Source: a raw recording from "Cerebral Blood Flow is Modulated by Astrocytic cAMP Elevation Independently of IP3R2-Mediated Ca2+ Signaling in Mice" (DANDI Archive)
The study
Astrocytes wrap the brain's blood vessels. The authors ask whether raising astrocyte cAMP changes vessel diameter, and whether that needs calcium release through the IP3 receptor type 2 (IP3R2). bPAC, a bacterial enzyme that makes cAMP under blue light, was expressed in mouse cortical astrocytes by AAV.

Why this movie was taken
It is one of many recordings from knockout and wild-type mice, not chosen for what it shows. An awake female IP3R2 knockout mouse with bPAC, 16 weeks old, was filmed from above over somatosensory cortex with a one-photon macroscope. Albumin-mScarlet labels blood plasma, so surface vessels are bright; cAMP and calcium are not shown. Left: fluorescence. Right: smoothed change from the first 14 s (mid-grey none, white +5%, black -5%). Bright lines along both walls mean widening, dark lines narrowing, one of each movement. Blue light is on at 14.2-15.2 s; dimming of all vessels during it is light leak. The clip is an excerpt, 0-89.4 s, 0.6 s per frame (3 raw frames averaged). Small sideways shifts were corrected and broad brightness changes divided out; slow, even brightening of all vessels can come from background bleaching. Scale not recorded.

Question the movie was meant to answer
Without IP3R2, does vessel diameter change after the blue-light pulse, and if so, in which vessels, in which direction and when?

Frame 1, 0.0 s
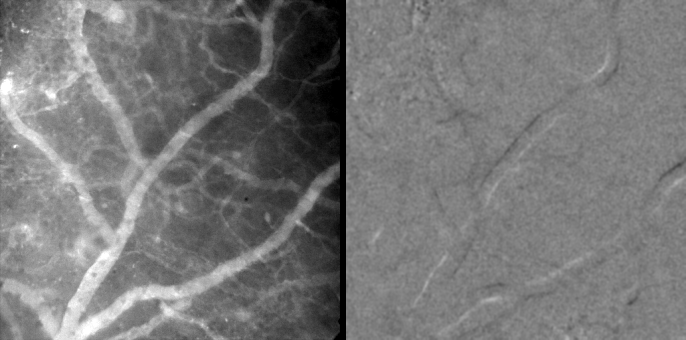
The pial vascular network of an awake mouse's somatosensory cortex is at rest, before any light pulse, with albumin-mScarlet filling the plasma. A main trunk and two side trunks, one below it and one opposite, meet at one edge of the field. Calibre and branching alone do not say whether they are arteries dividing or veins converging, as flow direction is not visible. A further wide vessel, the upper vessel, looks at first like a tributary of the main trunk, but most of it bends at the trunk and continues as a dimmer, blurred vessel that disappears beneath it. This suggests a crossing of two trees, one arterial and one venous.

In arteries and arterioles, smooth muscle sets diameter by contracting and relaxing, whereas veins have little muscle and mostly follow pressure and volume. Astrocyte endfeet cover penetrating arterioles and capillaries and form the glia limitans under the pial vessels, so they can release dilators or constrictors close to the wall. Blue light will make bPAC raise astrocyte cAMP; without IP3R2, the main route for calcium release from astrocyte stores is missing, so any diameter change would have to come about without it.

For now the trunks hold their calibre: one dark and one bright wall on the main trunk mean the tissue is slightly displaced. Faint dark streaks along a small branch over the upper vessel hint that it is marginally narrower than its pre-light average, perhaps a spontaneous fluctuation.

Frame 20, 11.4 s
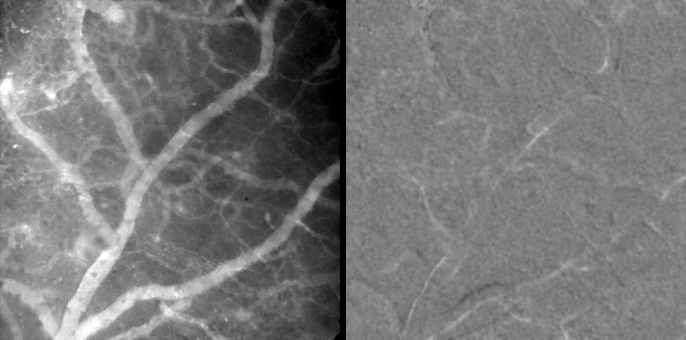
The three trunks show spontaneous, shared fluctuations in tone, with no bPAC activation yet. Together they widen to about 4% above their average at 4.2 s, are still slightly wide at 6.0 s, narrow by about 3% at 8.4 s and again at 10.2 s, and are near average or slightly wide at 11.4 s. The swings last only seconds and leave no net trend. Tissue shift accounts for some one-sided edges, as on the lower trunk at 11.4 s, but cannot widen both walls at once.

The upper vessel of similar calibre hardly takes part: where it nears the main trunk its width varies by only about 0.5%, against about 2% in the trunks. Arterial smooth muscle constantly adjusts its tone, while veins are steadier, so this difference hints that the trunks are arteries and the upper vessel a vein, though passive pressure swings are not excluded.

A small branch over the upper vessel goes from faintly dark at the start to faintly bright near 6.0 s, dims by 8.4 s and is bright again from 9.6 s, so it too fluctuates before any light. Any response to light must exceed these fluctuations.

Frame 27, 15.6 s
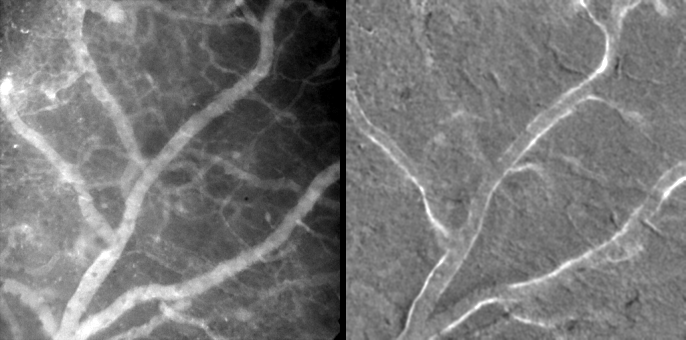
The three trunks, probably pial arteries, start to dilate within about a second of light onset. At 14.4 s they only dim, from light leak, and are no wider; by 15.0 s they are about 6% and by 15.6 s about 11% wider than before, more than twice the largest pre-light swing. The opposite side trunk leads with about 17%. Short branches leaving the trunks brighten with them, and so does the small branch over the upper vessel, while the upper vessel itself does not change.

Such a fast, large widening is typical of pial arteries: in awake mice that start to run, cortical arterioles dilate after about 0.6 s (PMC7556878), and pial arteries dilate by about 20% while veins dilate more slowly and by about 7% (PMC4181491). Smooth muscle is therefore probably relaxing, rather than veins filling.

The cause is open. The tissue also shifts as the light comes on and stays shifted, so the mouse may have startled, and arousal could relax the arteries. Blue light can dilate arterioles in mice without any light-driven protein (PMC5290324). Astrocyte cAMP could contribute, but this movie does not report it. The onset shows only that this dilation does not need IP3R2.

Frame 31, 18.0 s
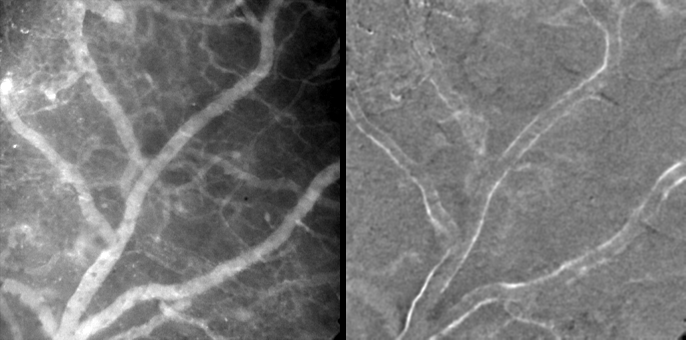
Arterial dilation peaks about two seconds after the light goes off, then half of it reverses within one frame. The trunks, probably pial arteries, are about 18% wider than before at 16.8-17.4 s: roughly 15% in the main trunk, 10-19% along the lower side trunk and 27% in the opposite one. Bright lines flank both walls over long stretches and the walls stay almost as sharp as before, so this is widening rather than tissue shift or defocus. By 18.0 s the trunks are still about 10% wide, and the short curved branch has lost most of its dilation.

Smooth muscle that relaxed is already contracting again. After a brief flash bPAC goes on making cAMP with a time constant of about 10 s (PMC8522238), so a dilation that halves this early does not simply follow the enzyme. A brief arousal response, or a direct effect of light on the muscle, could end sooner.

The upper vessel, probably a vein, now begins to widen as the arteries shrink: its wall lines brighten from 17.4 s, and by 18.0 s it is about 2% wider near the trunk and 5-6% farther away. A small, late widening is what a vein would show when extra blood arrives through dilated arteries.

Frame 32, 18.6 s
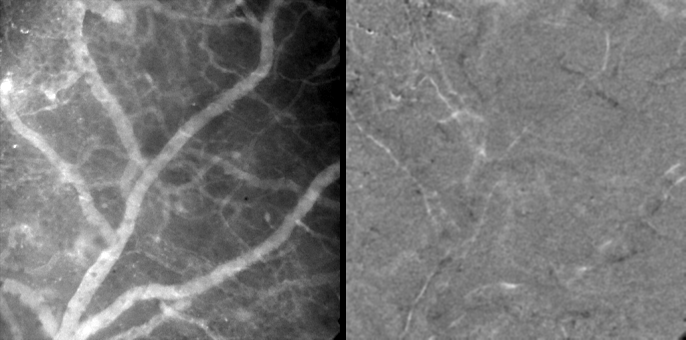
The trunks, probably pial arteries, have nearly returned to their pre-light calibre about 3.4 s after the pulse ended. The main trunk is only about 2% and the lower side trunk about 1-2% wider, within their resting swings, while the opposite side trunk, which dilated most, is still about 6% wide. Smooth muscle has thus undone most of a large dilation in about 1.2 s.

This recovery is quicker than bPAC's own shut-off, which makes continued cAMP production a poor match for the arterial time course. A brief arousal response fits better, though cAMP could start a dilation that other controls then end.

The upper vessel, probably a vein, stays wide while the arteries recover: paired bright lines follow its walls, and it is about 2% wider near the trunk and 6% farther away. Because its walls move apart as the trunks shrink, it follows a slower course of its own, as a vein downstream of the arterial response would. The small branch crossing it also stays bright.

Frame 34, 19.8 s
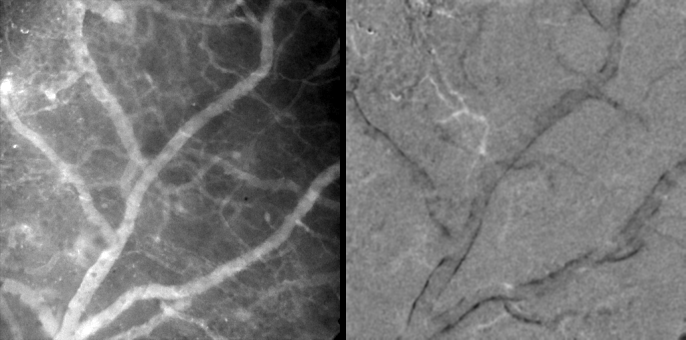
The trunks, probably pial arteries, constrict slightly past their resting calibre after the dilation. They are at baseline at 19.2 s and about 4% narrower by 19.8 s, when dark lines run along both walls of the lower main trunk and along much of the side trunks. Muscle tone may rebound after the dilation, but a narrowing of this size is only a little deeper than the swings before the light, so it need not be a specific response.

The upper vessel, probably a vein, keeps its slow widening, about 5% away from the trunk. Its continued width while the arteries narrow argues against one field-wide pressure swing or focus shift, and fits delayed venous filling. A cAMP effect on the vein or its surroundings cannot be excluded.

The small branching vessel that crosses it stays bright. It brightened at 15.0-15.6 s, together with the arteries, and has not followed them back, so its early onset resembles an arteriole while its persistence does not. Farther from the trunk, bright lines run along the upper vessel's two walls as well, so two signals overlap here: a wider vein and the brighter branch on top.

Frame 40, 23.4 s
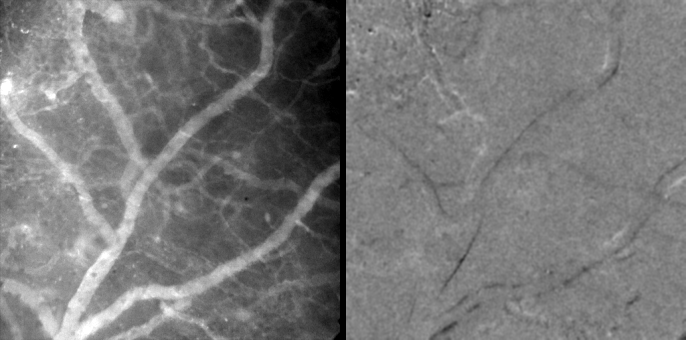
The slow widening of the upper vessel, probably a vein, begins to subside about 8 s after the pulse, while the arterial trunks fluctuate on the narrow side of rest. Its width away from the main trunk falls from about 5% above baseline at 19.8-21.0 s to about 2% at 23.4 s. A small venous widening that builds after the arterial peak and fades over several seconds suits blood draining from a cortex that was briefly overperfused.

The small branch crossing it remains bright from 19.8 to 22.8 s and is only slightly weaker by 23.4 s. Its persistence suggests a lasting change in that vessel, although the signal cannot separate a wider lumen from a change in depth.

The trunks, probably pial arteries, ease to about 2% below rest at 21.6 s, narrow again to about 4% at 22.8 s with sharp dark lines on both walls, and ease once more by 23.4 s. Such brief swings resemble the spontaneous tone changes before the light. Opposite-sign edges at the main trunk's upper bend show some tissue shift. No second arterial dilation has appeared while bPAC would probably still be making cAMP.

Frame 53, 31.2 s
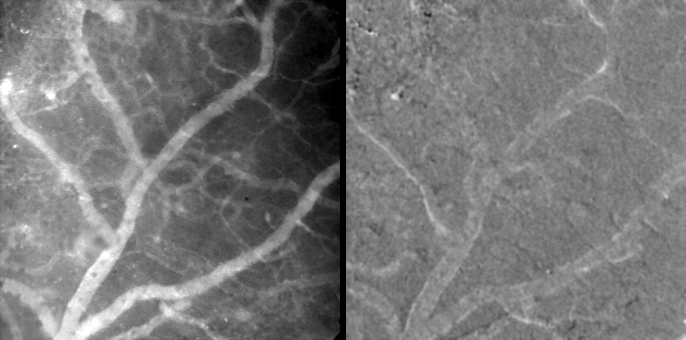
The slow venous response is over, and the arterial trunks begin to widen again. The upper vessel, probably a vein, returns to its resting width by about 30 s, having been wider for roughly 10 s after the arterial dilation. The small branch crossing it stays bright until about 26.4 s, weakens at 27.6 s and is at its resting level by 28.8 s, so it remained bright for about 12 s. That duration would suit either a cAMP effect or slow recovery from the arterial response, and a change in depth remains possible.

The trunks, probably pial arteries, narrow by about 4% at 27.6 s, are at baseline at 28.8 s and narrow again at 30.0 s, in the same range as before the light. These repeated reversals look like ordinary fluctuation of tone in an awake cortex, not a sustained response to astrocyte cAMP.

By 31.2 s the main and lower side trunks are about 2% and the opposite side trunk about 4% wider than at rest. Their lumens also brighten, so focus or plasma signal may add to this, but the walls do move apart.

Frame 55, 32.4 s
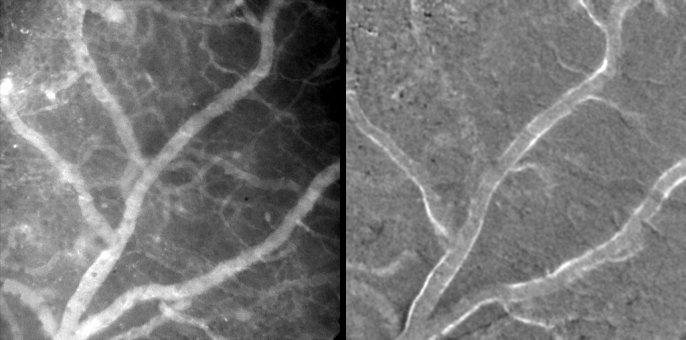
The trunks, probably pial arteries, dilate again, about 17 s after the pulse with no light to trigger it. The widening that began at 31.2 s reaches about 6% at 31.8 s and 10% at 32.4 s, with 16% in the opposite side trunk. Bright lines flank both walls along much of all three trunks, and the short curved branch dilates with them.

The same vessels respond in the same order of size as after the light: the opposite side trunk most, the upper vessel not at all. This is what spontaneous arousal or a small movement would do, by relaxing arterial smooth muscle throughout the field. The tissue also shifts abruptly at 31.8 s, which supports movement, although wider arteries could themselves push the tissue.

The recurrence without light shows that bPAC activation is not needed for this kind of dilation, and so weakens, without excluding, its role in the first. The upper vessel, probably a vein, again fails to follow the fast arterial change, and the small branch over it does not brighten this time. A delayed cAMP effect remains possible, but should then last beyond a few seconds.

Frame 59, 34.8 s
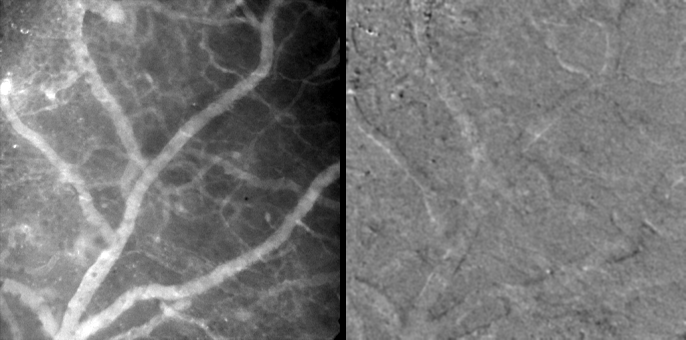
The second arterial dilation peaks and collapses, so it is another transient and not a lasting response. The trunks, probably pial arteries, go on widening to about 13% above rest at 33.6 s, with 20% in the opposite side trunk. They fall to about 7% at 34.2 s and to within 1-2% of rest at 34.8 s.

Its build-up over about 2.5 s, followed by an even quicker return, matches the first dilation, at about two-thirds of its size. The likeness favours one shared mechanism, probably arousal or movement relaxing arterial muscle for a moment, over a delayed cAMP effect, which was expected to last longer. Behaviour was not recorded, so this remains an inference.

As the arteries shrink, the upper vessel, probably a vein, brightens inside its lumen toward the main trunk, most strongly at 34.8 s. Its width does not measurably change, unlike after the first dilation. The delayed brightening may mean more plasma in the vein as the arterial inflow reaches it, but slight changes in depth or in haze from the neighbouring artery could also produce it.

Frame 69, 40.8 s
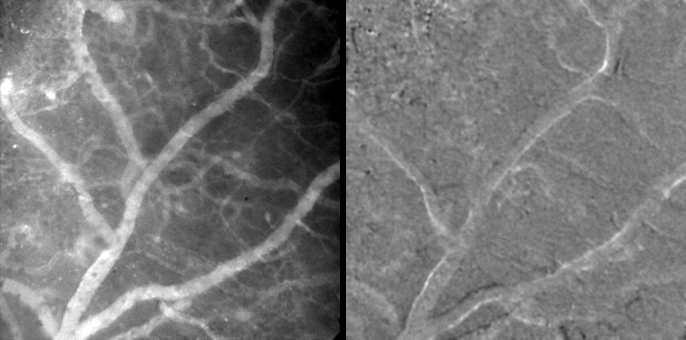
The trunks, probably pial arteries, narrow twice and then begin to widen, about 25 s after the pulse, so they are fluctuating around their old calibre rather than settling at a new one. They are about 4% narrow at 36.6 s, with dark lines on both walls, at baseline at 37.8 s and about 3% narrow at 39.0 s, when some edges are one-sided and part of the signal is tissue shift. By 40.8 s they are about 3% wide. Bright lines then lie often on one wall, but the walls have moved apart slightly.

These swings repeat every two to three seconds and stay within the range seen before the light. They probably reflect the continuous adjustment of arterial tone in an awake animal, with small movements adding to it, rather than sustained cAMP signalling.

The late lumen brightening of the upper vessel, probably a vein, fades by 36.6 s, so it was brief. A thin curved branch at the upper bend has been slowly gaining signal since about 24 s, whether the arteries widen or narrow. It may be widening a little, but slow background bleaching or a drift in depth would look the same.

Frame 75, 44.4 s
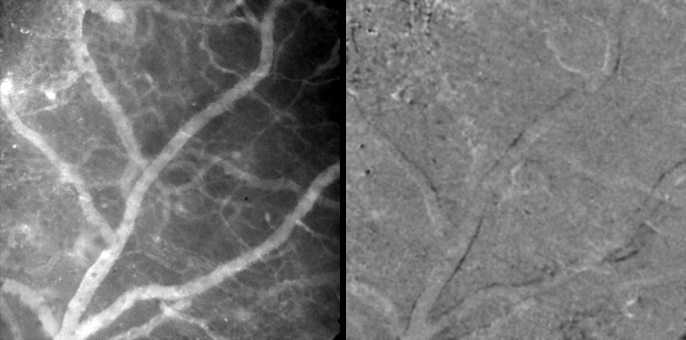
The trunks, probably pial arteries, go through another small dilation 27-29 s after the pulse and end slightly narrow, so no sustained response has appeared. The modest widening of 40.8 s is gone by 42.0 s, returns at 42.6 s and reaches about 5% at 43.2-43.8 s, with 7-8% in the opposite side trunk. Much of the brightening lies on one wall, and the lower side trunk near its confluence has a dark wall opposite the bright one, so tissue shift adds to the signal, but the distance between the walls does increase. By 44.4 s, within one frame, the arteries are 1-2% narrower than at rest.

This swing barely exceeds the largest one before the light and resembles a weaker version of the second dilation: again probably a brief relaxation of muscle with movement or arousal.

The upper vessel, probably a vein, brightens slightly toward the main trunk as the arteries shrink, as after the two larger dilations. The recurrence ties this brightening to the arterial swings rather than to the single light pulse. The thin curved branch at the upper bend stays bright throughout.

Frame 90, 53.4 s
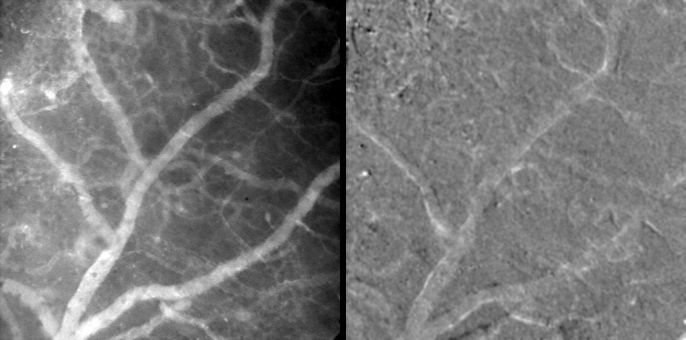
The trunks, probably pial arteries, keep fluctuating without reaching a new calibre, now 30-38 s after the pulse. They narrow by about 4% at 47.4-48.0 s, when dark lines flank both walls of the lowest main trunk and part of the lower side trunk. They are slightly wide at 49.2 s, about 2% narrow at 50.4 s, near rest at 51.6 s and about 4% narrow again at 52.2 s. The narrowings are as deep as the one that followed the light-pulse dilation, yet no dilation of that kind precedes them, so that undershoot was probably not special.

At 53.4 s the opposite side trunk brightens near its confluence, mostly along one wall with some dark edges opposite; it is only about 3% wider, so most of this is tissue shift. Fluctuating tone with small movements still fits better than sustained cAMP signalling.

The thin curved branch at the upper bend stays bright throughout, whatever the artery beside it does, and a small vessel beside the main trunk has also been brighter since about 38-40 s. Slow, local widening is possible, but these signals start long after the pulse, and gradual background bleaching or drift in depth could produce them.

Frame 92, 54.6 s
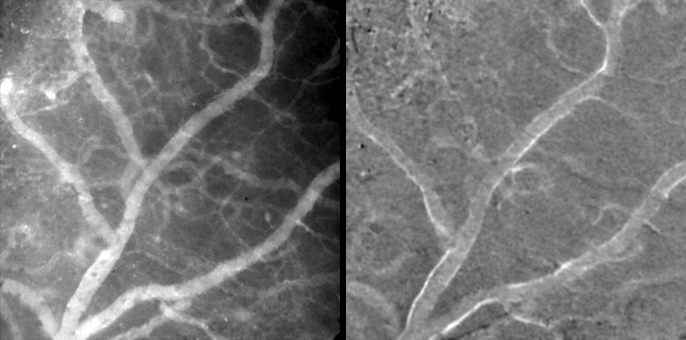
The trunks, probably pial arteries, dilate clearly for a third time, about 39 s after the pulse and again with no light to trigger it. From the slight, one-sided brightening of 53.4 s they reach about 6% above rest at 54.0 s and 8% at 54.6 s, with 11-12% in the opposite side trunk. Bright lines now run along both walls of the lowest main trunk and most of the lower side trunk, so widening outweighs tissue shift, although shift also increased just before it.

The onset takes about a second and is shared by trunks far apart, with the opposite side trunk again changing most. This suits arterial muscle relaxing under a common signal, probably arousal or movement. Recurrence this late further weakens a necessary link between such dilations and the single bPAC activation.

The thin curved branch at the upper bend stays bright as the arteries widen, with at most a slight dip, so its slow signal appears independent of the trunks.

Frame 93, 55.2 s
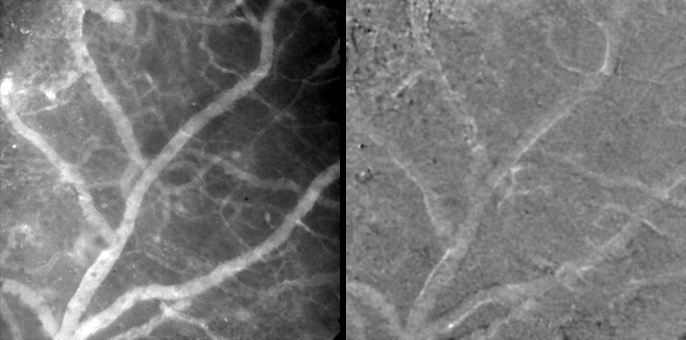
The third arterial dilation ends abruptly, like the second: within one frame the trunks, probably pial arteries, shrink from about 8% to 2% above rest, with 3-4% left in the opposite side trunk. Residual widening is patchy, with a bright line on one wall of the main trunk below its upper bend. A return this quick means that arterial muscle regains its tone almost at once, as after a momentary arousal response, and does not resemble the slower decline of bPAC activity.

As the arteries shrink, the upper vessel, probably a vein, brightens in its lumen toward the main trunk, as after the earlier dilations. This fits arterial inflow reaching the vein with a delay of about half a second to a second, though its width does not measurably change and a small depth change could contribute. The small branch that crosses it, which brightened after the light, does not brighten now.

A thin vessel between the main and lower side trunks turns from a dark-edged streak to bright, and fine strands show up across the lower side trunk. Their simultaneous appearance fits a small shift in position or depth at least as well as dilation.

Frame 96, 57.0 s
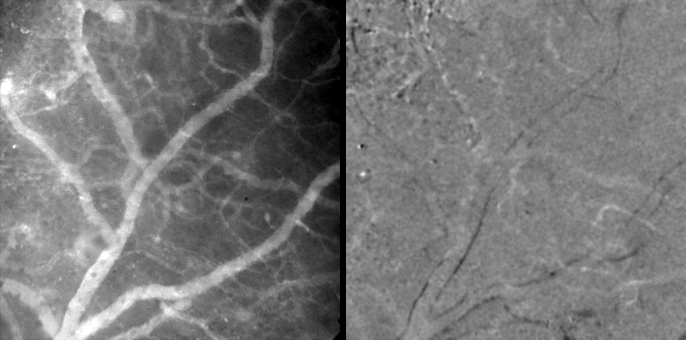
The trunks, probably pial arteries, finish their third recovery and then become narrower than before the light, about 42 s after the pulse. They are about 1% wide at 55.8 s, 2% narrow at 56.4 s and 4% narrow at 57.0 s, when dark lines flank both walls of the lowest main trunk and run along parts of the lower side trunk. Tissue shift may still contribute higher up.

Each clear dilation has been followed by a narrowing of this kind, which could mean that muscle tone rebounds. But equally deep narrowings occurred at 27.6, 47.4 and 52.2 s without a large dilation before them, and ones of 3% before the light. The undershoot is therefore more likely part of the ongoing fluctuation of arterial tone than a stereotyped consequence of dilation, and it gives no sign of a cAMP response.

The small vessel beside the main trunk and a fine arched strand near the lower side trunk stay bright as the arteries narrow, so their slow signal is not set by the trunks. They may be slightly wider vessels, but slow bleaching or a depth change could also explain them.

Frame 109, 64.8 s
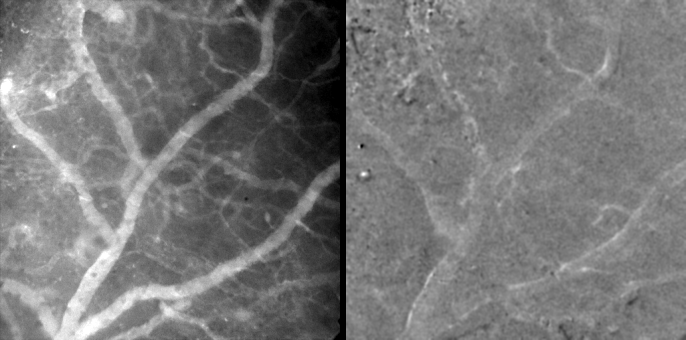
The trunks, probably pial arteries, continue to fluctuate 43-50 s after the pulse, still without a stable new calibre. They are near baseline at 58.2 s and about 4% narrow at 59.4 s, when dark lines run along both walls of much of the main and lower side trunks. They recover by 60.6 s, narrow by about 2% at 61.2-61.8 s and again at 63.6 s, and are 1-3% wide at 64.8 s. The narrowings come every two to two and a half seconds, faster than the usual slow vasomotion of arteries. They could reflect small rhythmic movements or a breathing-related rhythm blurred by the frame averaging, so their origin is uncertain.

The later brightening spreads across the lumen, which limits any claim of widening and fits slow background bleaching. Nothing here resembles a sustained cAMP response.

The thin curved branch at the upper bend, the small vessel beside the main trunk and the arched strand remain bright while the arteries narrow and widen. They may be slightly wider, but lasting depth change or bleaching could produce the same signal, and nothing dates their onset to the light.

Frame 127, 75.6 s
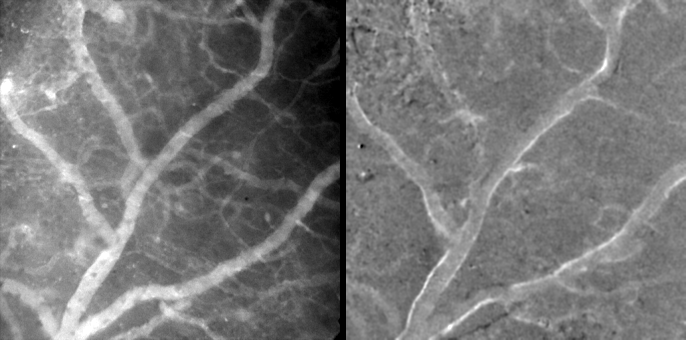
The trunks, probably pial arteries, dilate again about 60 s after the pulse, with no light to trigger it. Before this they narrow by about 4% at 68.4 s and fluctuate, with tissue shift at 72.0 s, and are still about 2% narrow at 73.8 s. They then reach about 5% above rest at 75.0 s and 7% at 75.6 s, with 11% in the opposite side trunk. Bright lines flank both walls of the lowest main trunk and much of the opposite side trunk; elsewhere one wall is brighter.

The pattern across the vessels matches the earlier dilations, at little more than a third of the first one's size. Recurrent relaxation of arterial muscle with arousal still fits better than lasting cAMP action, although little tissue shift accompanies this event.

The small branch over the upper vessel also brightens, between 73.8 and 75.6 s, in step with the trunks. It did the same after the light but not in the second and third dilations, so its signal is neither unique to the pulse nor a regular companion of the arteries. The thin curved branch at the upper bend and the arched strand keep their slow signal as the trunks widen.

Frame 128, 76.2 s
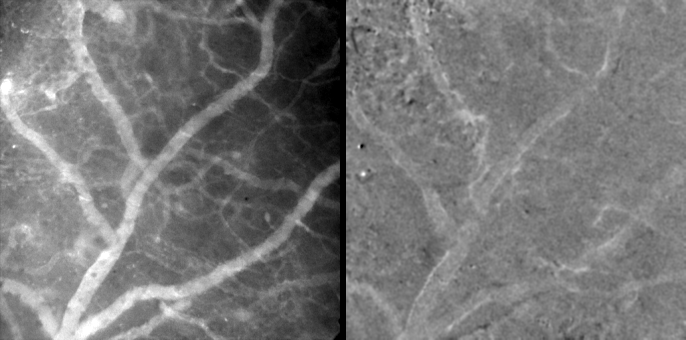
This arterial dilation collapses about 61 s after the pulse: within one frame the trunks, probably pial arteries, shrink from about 7% to 2% above rest. The opposite side trunk, which dilates most each time, is still about 5% wide. The short curved branch beside the main trunk almost returns to baseline. As before, muscle tone recovers too quickly to follow a decline in astrocyte cAMP, and there has been no light for a minute.

As the arteries shrink, the lumen of the upper vessel, probably a vein, brightens toward the main trunk, as after all the clear dilations. Venous filling after the arterial peak would produce this order. Its width does not increase, so more plasma signal in the light path, rather than a wider wall, is all that can be claimed, and a depth change cannot be excluded.

The small branch over the upper vessel stays bright while the arteries recover, as it did after the first dilation. The thin curved branch at the upper bend and the arched strand barely change.

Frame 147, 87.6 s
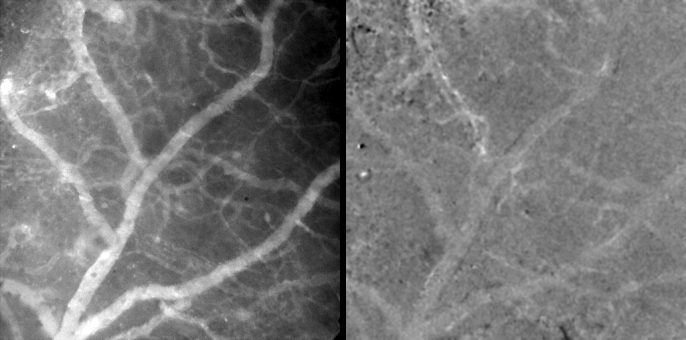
The trunks, probably pial arteries, are at their pre-light calibre about 72 s after the pulse, so they show no lasting diameter change. On the way they narrow by about 4% at 78.6 s and 81.0 s and widen by about 3% at 82.8 s, with 5-6% in the opposite side trunk; some edges are one-sided and reflect tissue shift. By 87.6 s the walls of the main and lower side trunks are where they began. Their lumens are diffusely brighter, which fits background bleaching better than widening.

The upper vessel, probably a vein, has not dilated either. Away from the main trunk it is brighter along one wall and darker along the other, and its width is if anything slightly below rest, so its conspicuous edges show displacement within the tissue.

The small branch crossing it has stayed bright since about 75 s. It may be a dilated arteriole or have moved in depth, and the displacement of the vessel beneath it makes position a real alternative. Its late return does not tie it to bPAC activation. The arched strand is brightest at about 78 s and then weakens.

